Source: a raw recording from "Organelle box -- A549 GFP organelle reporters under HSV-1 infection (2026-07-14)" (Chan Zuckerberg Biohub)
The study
Live A549 human lung adenocarcinoma cells, each well carrying one GFP-tagged organelle marker, are left uninfected or given mCherry-tagged herpes simplex virus 1 (HSV-1) at MOI 3 and imaged on a spinning-disk confocal.

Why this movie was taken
It is one field (well C6, virus added) of a collection filming several organelle reporters with and without infection; it was not chosen for what it shows. Top left: GFP-tagged ATP1B3, a plasma membrane marker, as a maximum projection that may not span the whole cell depth. Top right: label-free phase, reconstructed from brightfield, one plane. Bottom left: the virus's mCherry, which fills infected cells, one plane. Bottom right: Hoechst (DNA), one plane. Six frames, at 0, 3, 6, 9, 12 and 15 h after virus was added; 0.351 µm per pixel. Cells can move, divide or detach unseen between frames. Fluorescence is shown with gamma 0.7 and fixed contrast, and the brightest parts can saturate; bleaching, drift and focus are not corrected. Uninfected fields with the same marker are available for comparison.

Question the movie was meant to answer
Do the ATP1B3 signal, cell shape, nuclei and viral mCherry signal change over 15 h after adding HSV-1, and if so, when and in which cells?

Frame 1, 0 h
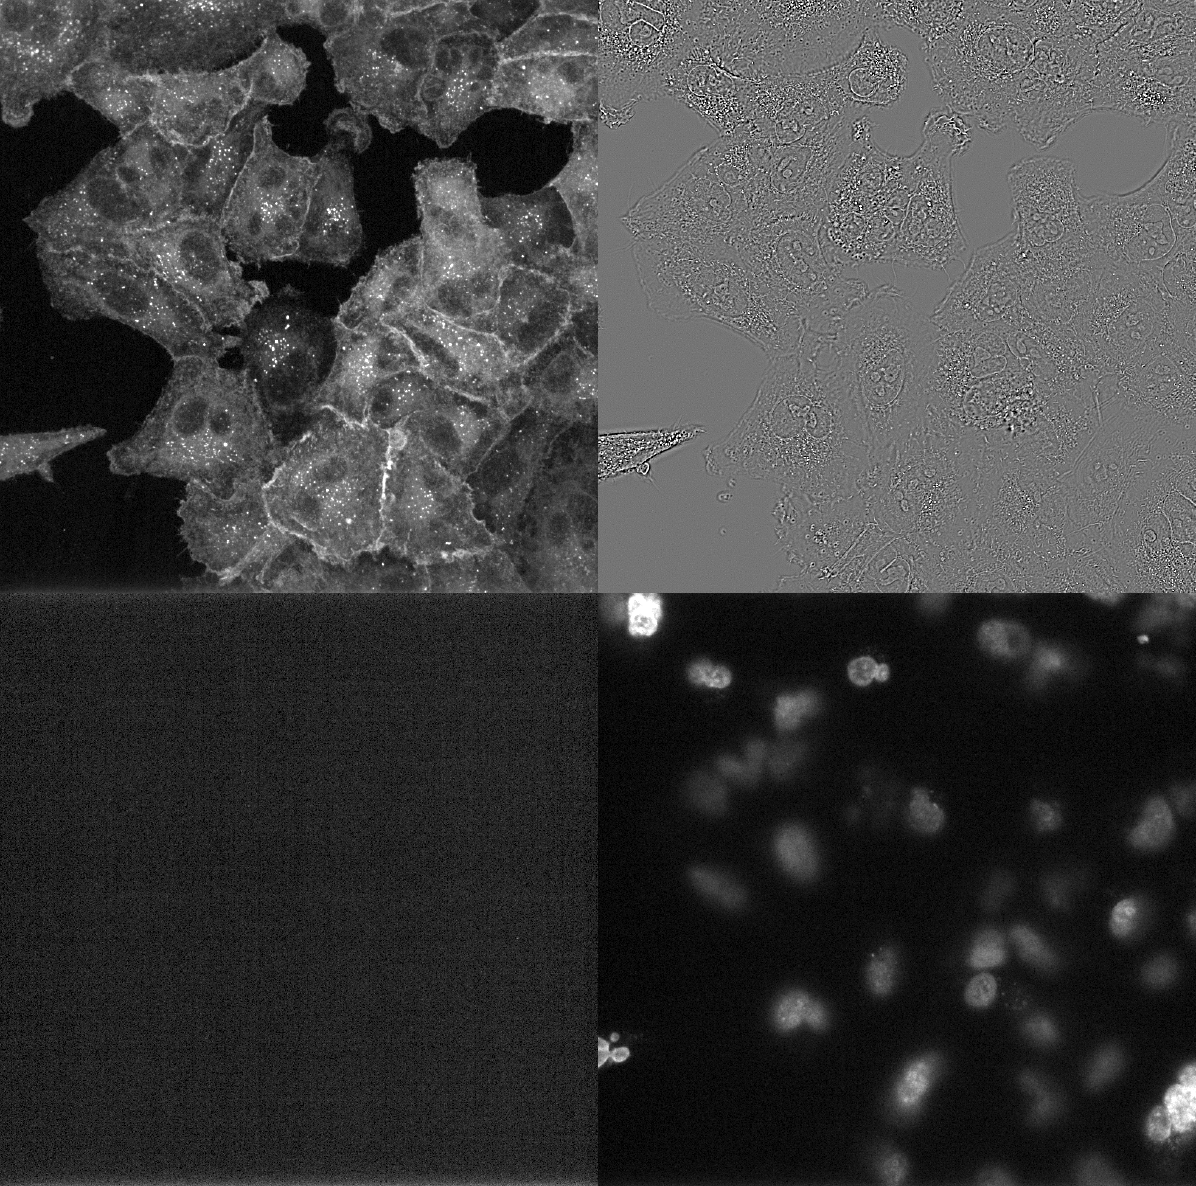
These A549 cells are alveolar-type lung carcinoma cells, growing as spread, epithelial-like islands with cell-free gaps. ATP1B3 is the β3 subunit of the Na,K-ATPase; β subunits fold and escort the catalytic α subunit from the ER to the surface, where the pump exports Na⁺ and imports K⁺, sustaining ion gradients and cell volume. Its tag therefore reports both the plasma membrane and the traffic supplying and recycling it.

HSV-1 fuses with the cell membrane or enters by endocytosis, sends its capsid to a nuclear pore, and expresses its genes in the nucleus. mCherry should rise only after viral expression begins, so it dates infection cell by cell. At MOI 3, most cells should receive virus, though not synchronously.

At 0 h the cells look uninfected: mCherry is at background. ATP1B3 lines cell contacts and ruffled free edges, most strongly between two neighbours in the lower island, and covers the cell surfaces as a haze. Bright perinuclear puncta are probably endosomes, lysosomes or Golgi-derived carriers. Expression varies between cells. Phase shows flat cells with granular cytoplasm and clear nucleoli. Several cells have paired or lobed nuclei. A few very bright, clumped Hoechst bodies lie within attached cells, so they are more probably multilobed or multiple nuclei than dying cells, although most nuclei are too blurred to be sure.

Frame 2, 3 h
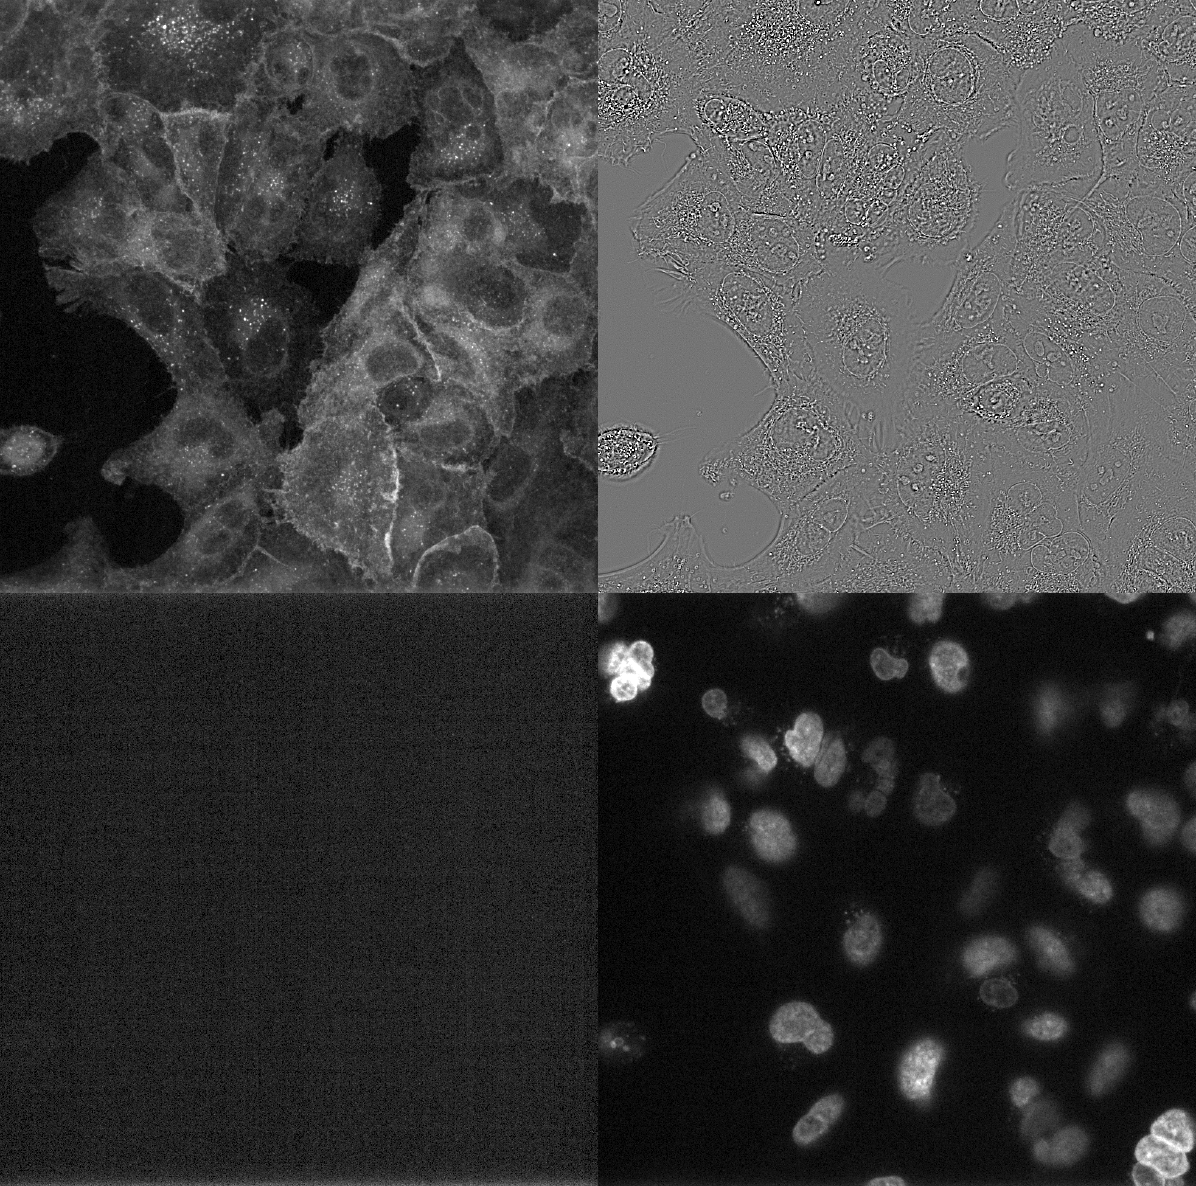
Viral gene expression is only at the edge of detection at 3 h. The isolated cell at the left edge carries a trace of mCherry matching its outline; every other cell is at background. HSV-1 immediate-early and early genes are usually active by now in other cells, so virus may already be inside more nuclei, with too little reporter made or matured to see.

The cells meanwhile keep crawling and remodelling contacts. Those around the upper gap spread and close ranks, as uninfected fields do at this age, so the culture as a whole is not yet retracting. The left-edge cell has pulled in from a spindle to a compact oval. As it is also the first to express, this could be an early viral effect, but one cell cannot show it.

ATP1B3 still lines the strong contact in the lower island, but its perinuclear puncta are fewer and dimmer in many cells. The brightest puncta have lost about a third of their signal, more than in two uninfected fields (0 to 14%). Altered endosomal traffic could do this; a focal shift could contribute, since nuclei are also sharper.

The brightest Hoechst clusters resolve into smooth-rimmed lobes within spread cells, as expected of multilobed or multinucleate living cells.

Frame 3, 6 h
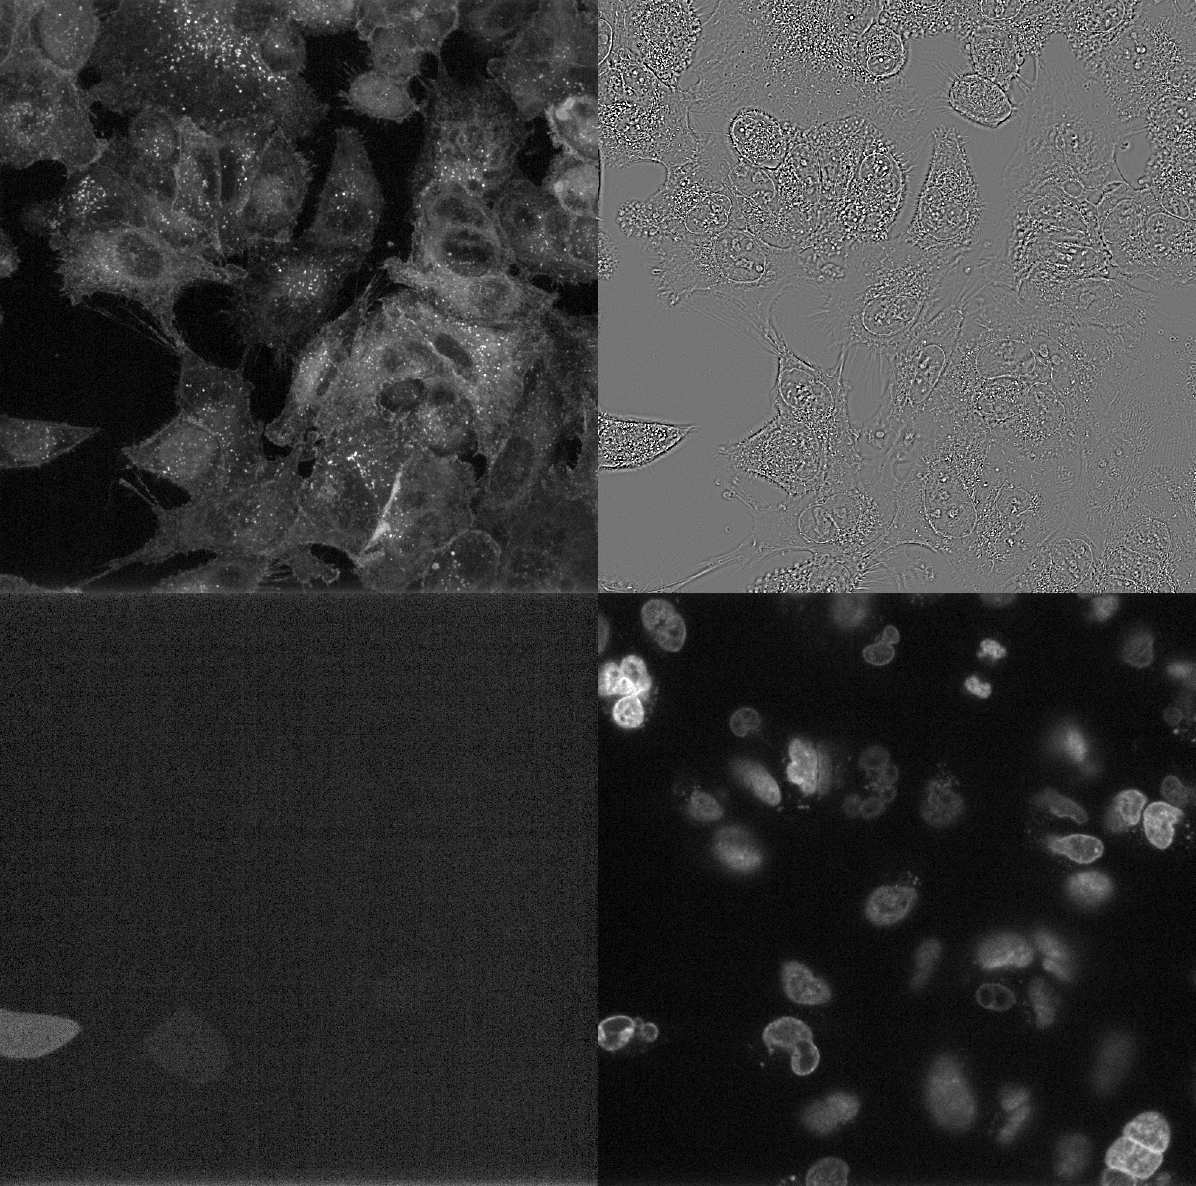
Viral gene expression is now plain, but in very few cells. mCherry fills the isolated cell at the left edge and, more faintly, a neighbour on the left side of the lower island; a third cell inside the lower island carries a trace. The left-edge cell has re-extended into a spindle, so its rounding at 3 h was reversible even as expression rose.

In all three cells Hoechst outlines the nuclear rim around a paler interior; the neighbour's bilobed nucleus was evenly filled at 3 h. HSV-1 replication compartments are known to push host chromatin outward as they enlarge (PMC6832731), which probably explains this. A few mCherry-negative nuclei also look rimmed. Nuclei this hollow are absent from two uninfected fields at 6 h, so infection not yet visible in mCherry is likelier than focus.

Near the top, two small, compact chromatin masses lie in adjoining rounded cells where one large nucleus sat, probably newly divided daughters without detectable mCherry.

ATP1B3 puncta partly recover in brightness but stay below 0 h, so part of their 3 h dimming was transient. The lower contact has shortened, and mCherry-negative cells pull apart, leaving retraction fibres. Uninfected fields are still closing their gaps at this time, so retraction is associated with virus exposure, although no signal here shows which of these cells are infected.

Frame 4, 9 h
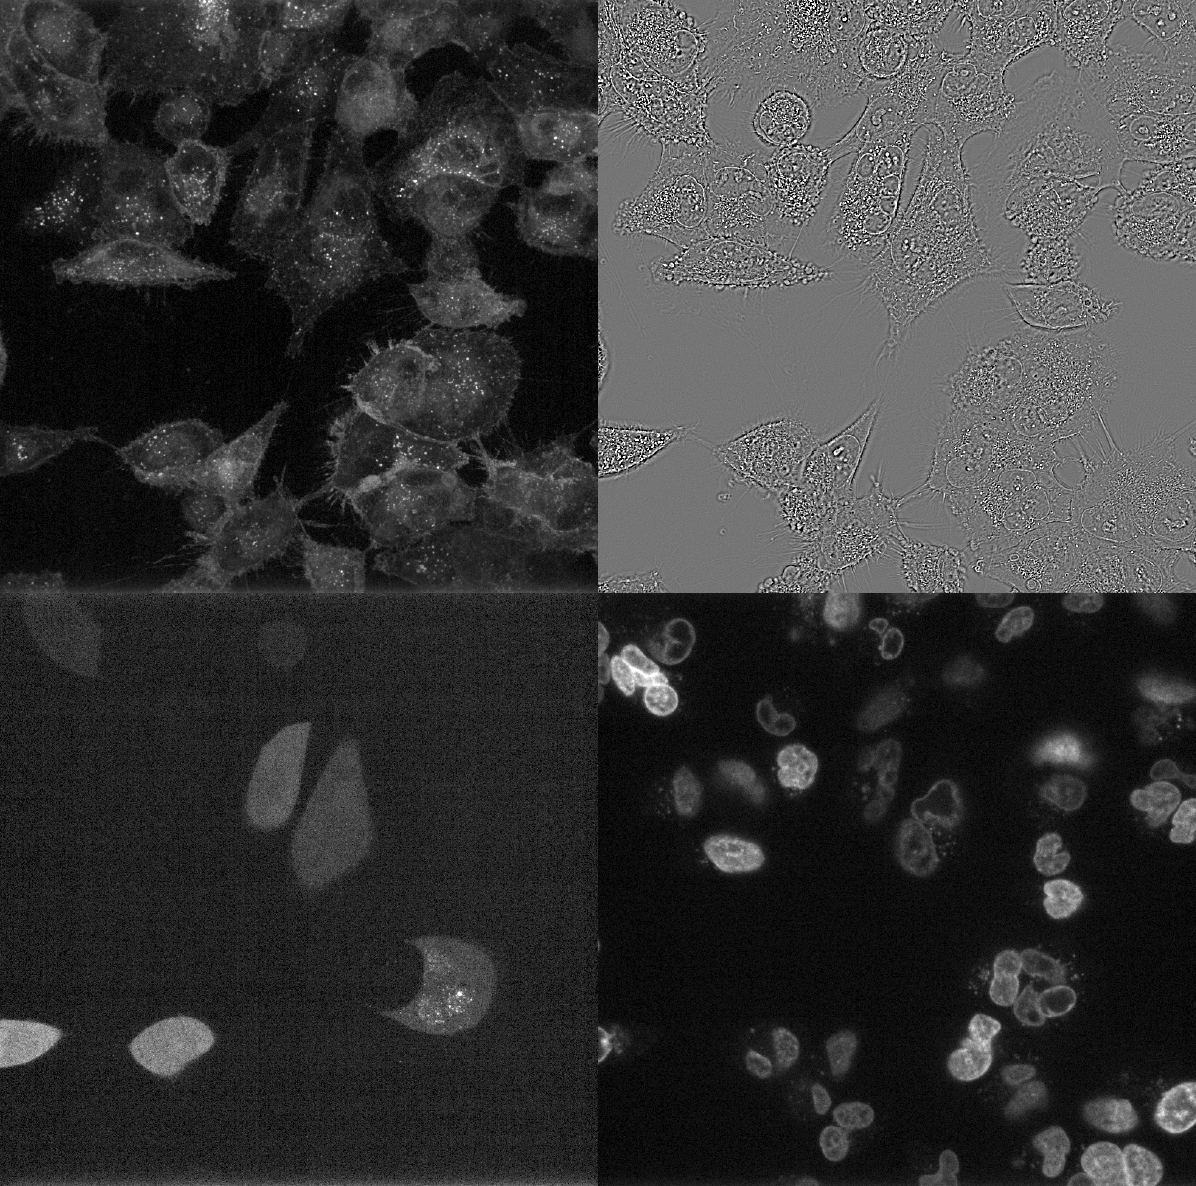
Viral gene expression now fills about seven cell bodies, and infected cells have probably begun to fuse. The left-edge cell and its neighbour have strengthened; two adjoining upper-centre bodies, a large one in the lower island and, faintly, two cells near the top are new or newly clear. The compact rounded cell near the upper-left group shows only a trace. This staggered onset probably reflects unequal entry and initiation; with another mCherry HSV-1 in Vero cells at MOI 5, onsets varied by more than 3 h (PMC5671993).

The fainter upper-centre body has one outline and nearly even mCherry around two touching nuclei, with no ATP1B3 boundary between them, where two separate mononucleate cells stood at 6 h. The lower-island body likewise holds three nuclei. HSV-1 glycoproteins can fuse neighbouring cells, though clinical isolates rarely form syncytia (PMC13556964); overlapping cells are the alternative. Bright mCherry puncta in the lower body are perhaps aggregates or lysosomal protein.

Chromatin is rimmed or hollow in several positive nuclei. The faintly positive round cell at the top already had a rimmed nucleus while mCherry-negative at 6 h, so rimming can precede detectable reporter.

The islands have broken into retracted, spindle-shaped or rounded cells with retraction fibres, and several mCherry-negative margins bleb. The strong ATP1B3 contact is gone, but other lower-island contacts, surface signal and puncta persist. Uninfected fields are nearly confluent at 9 h, so imaging or ordinary motility alone does not explain the retraction; undetected infection or a response to virus exposure is more likely.

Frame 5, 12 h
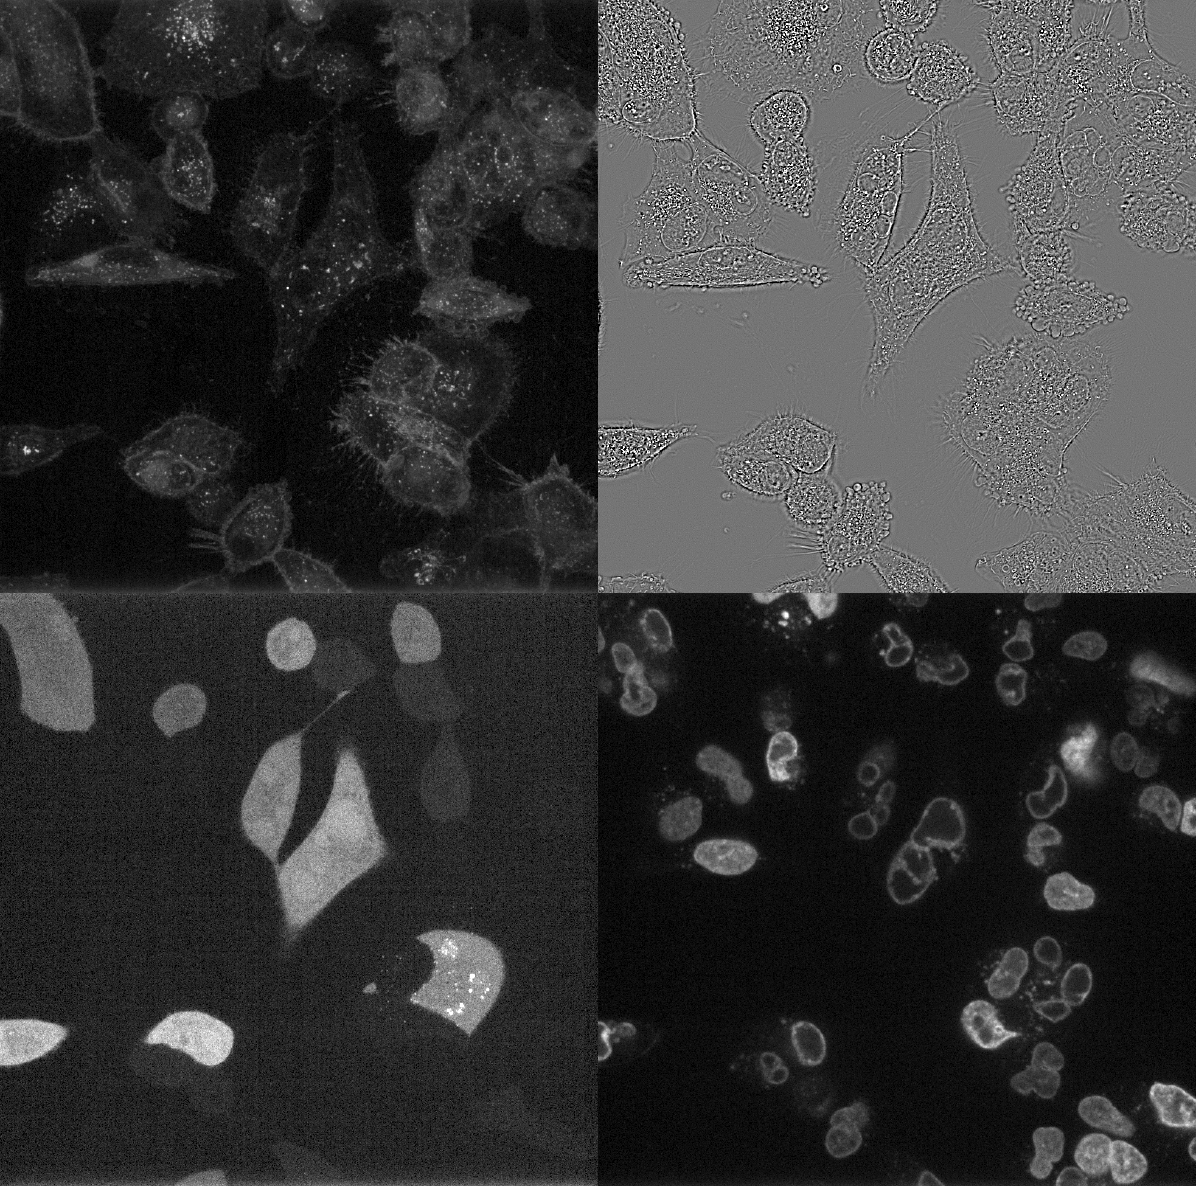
Viral expression is now both spreading and intensifying: about ten cell bodies carry clear mCherry and about nine more are faintly positive. One near the upper right went from background to clear signal within 3 h, and the rounded cell near the upper-left group from a bare trace, so expression rises steeply once under way. Several faint cells adjoin brighter ones. Local spread could produce this, but late-starting primary infections could too.

In the brighter of the two upper-centre bodies, both nuclei are now large and hollow, with chromatin in a thin rim and bridging strands; the lower was more filled at 9 h. This strengthens the case for replication compartments displacing chromatin. The nucleus of the blebbed cell attached to the rounded upper-left cell has also hollowed, though that cell's mCherry is still at background. Both upper-centre bodies stay elongated and attached, so advanced expression does not require rounding.

Puncta in the lower-island body have brightened and coarsened, favouring progressive accumulation. Several mCherry-negative or barely positive cells have strongly blebbed margins, indicating cortical stress; two uninfected fields show no such widespread blebbing. ATP1B3 surface haze dims in positive and negative cells alike, to about 30% of its 0 h level against 65 to 75% in two uninfected fields, so bleaching alone does not account for the loss. Lower surface supply, internalisation or changed cell shape could.

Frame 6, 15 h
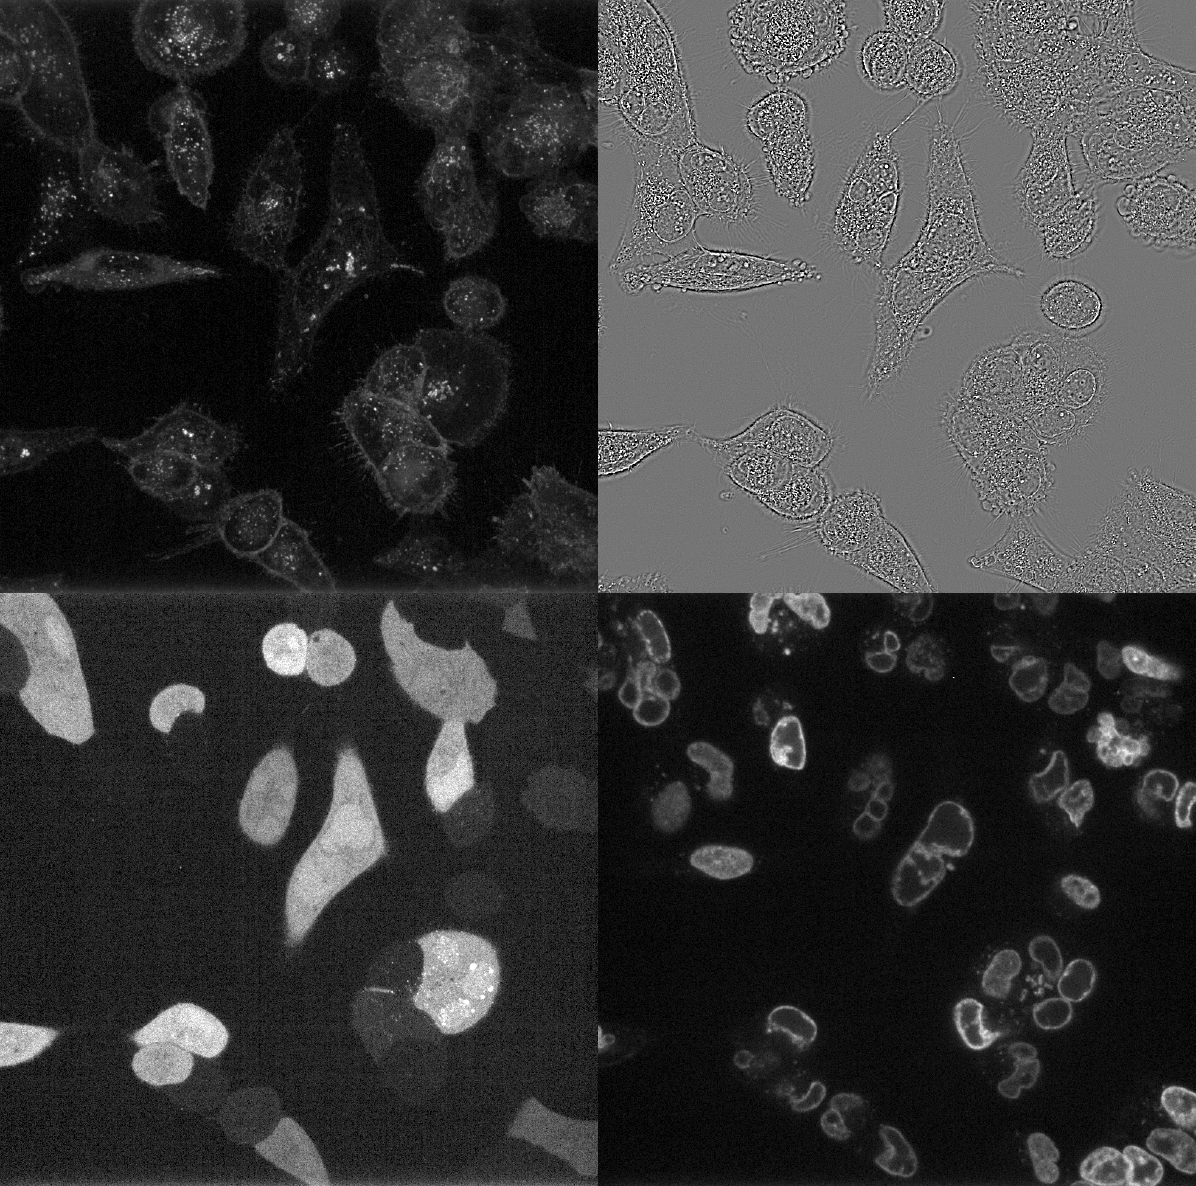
Infection now reaches roughly two dozen cells, and the late starters are catching up. Several cells faint at 12 h are now clearly positive, including the second rounded cell at the top, the upper-right spindle and the lower-left neighbour. At the upper right, a bright cell and a faint neighbour have given way to one evenly filled body with about three nuclei, probably another fusion that shared the mCherry between them. New faint signal appears mainly beside brighter cells, as in the lower island; local spread is possible, but most cells have positive neighbours, so position alone cannot separate it from late primary infection.

Two cells that blebbed without mCherry at 12 h have rounded and turned faintly positive, so their blebbing may have been an early infection effect. The blebbed spindle at upper left is still mCherry-negative with filled chromatin, so blebbing does not always herald expression. Rounding is not universal: the bright upper-centre bodies remain elongated.

In the brighter of these, mCherry is modestly enriched over both nuclei, and ATP1B3 puncta have gathered into coarse juxtanuclear clumps, probably reorganised endosomes or Golgi. Such clustering is not seen in every positive cell. Thin ATP1B3 contact lines still separate lower-island cells, although surface haze has fallen further.

The bottom cell, faint at 12 h, is now bright with crescent-shaped chromatin. Most of the mCherry-negative group at upper left keeps filled nuclei. About half of measurable nuclei are hollow, against almost none in two uninfected fields, supporting a viral cause for chromatin displacement.

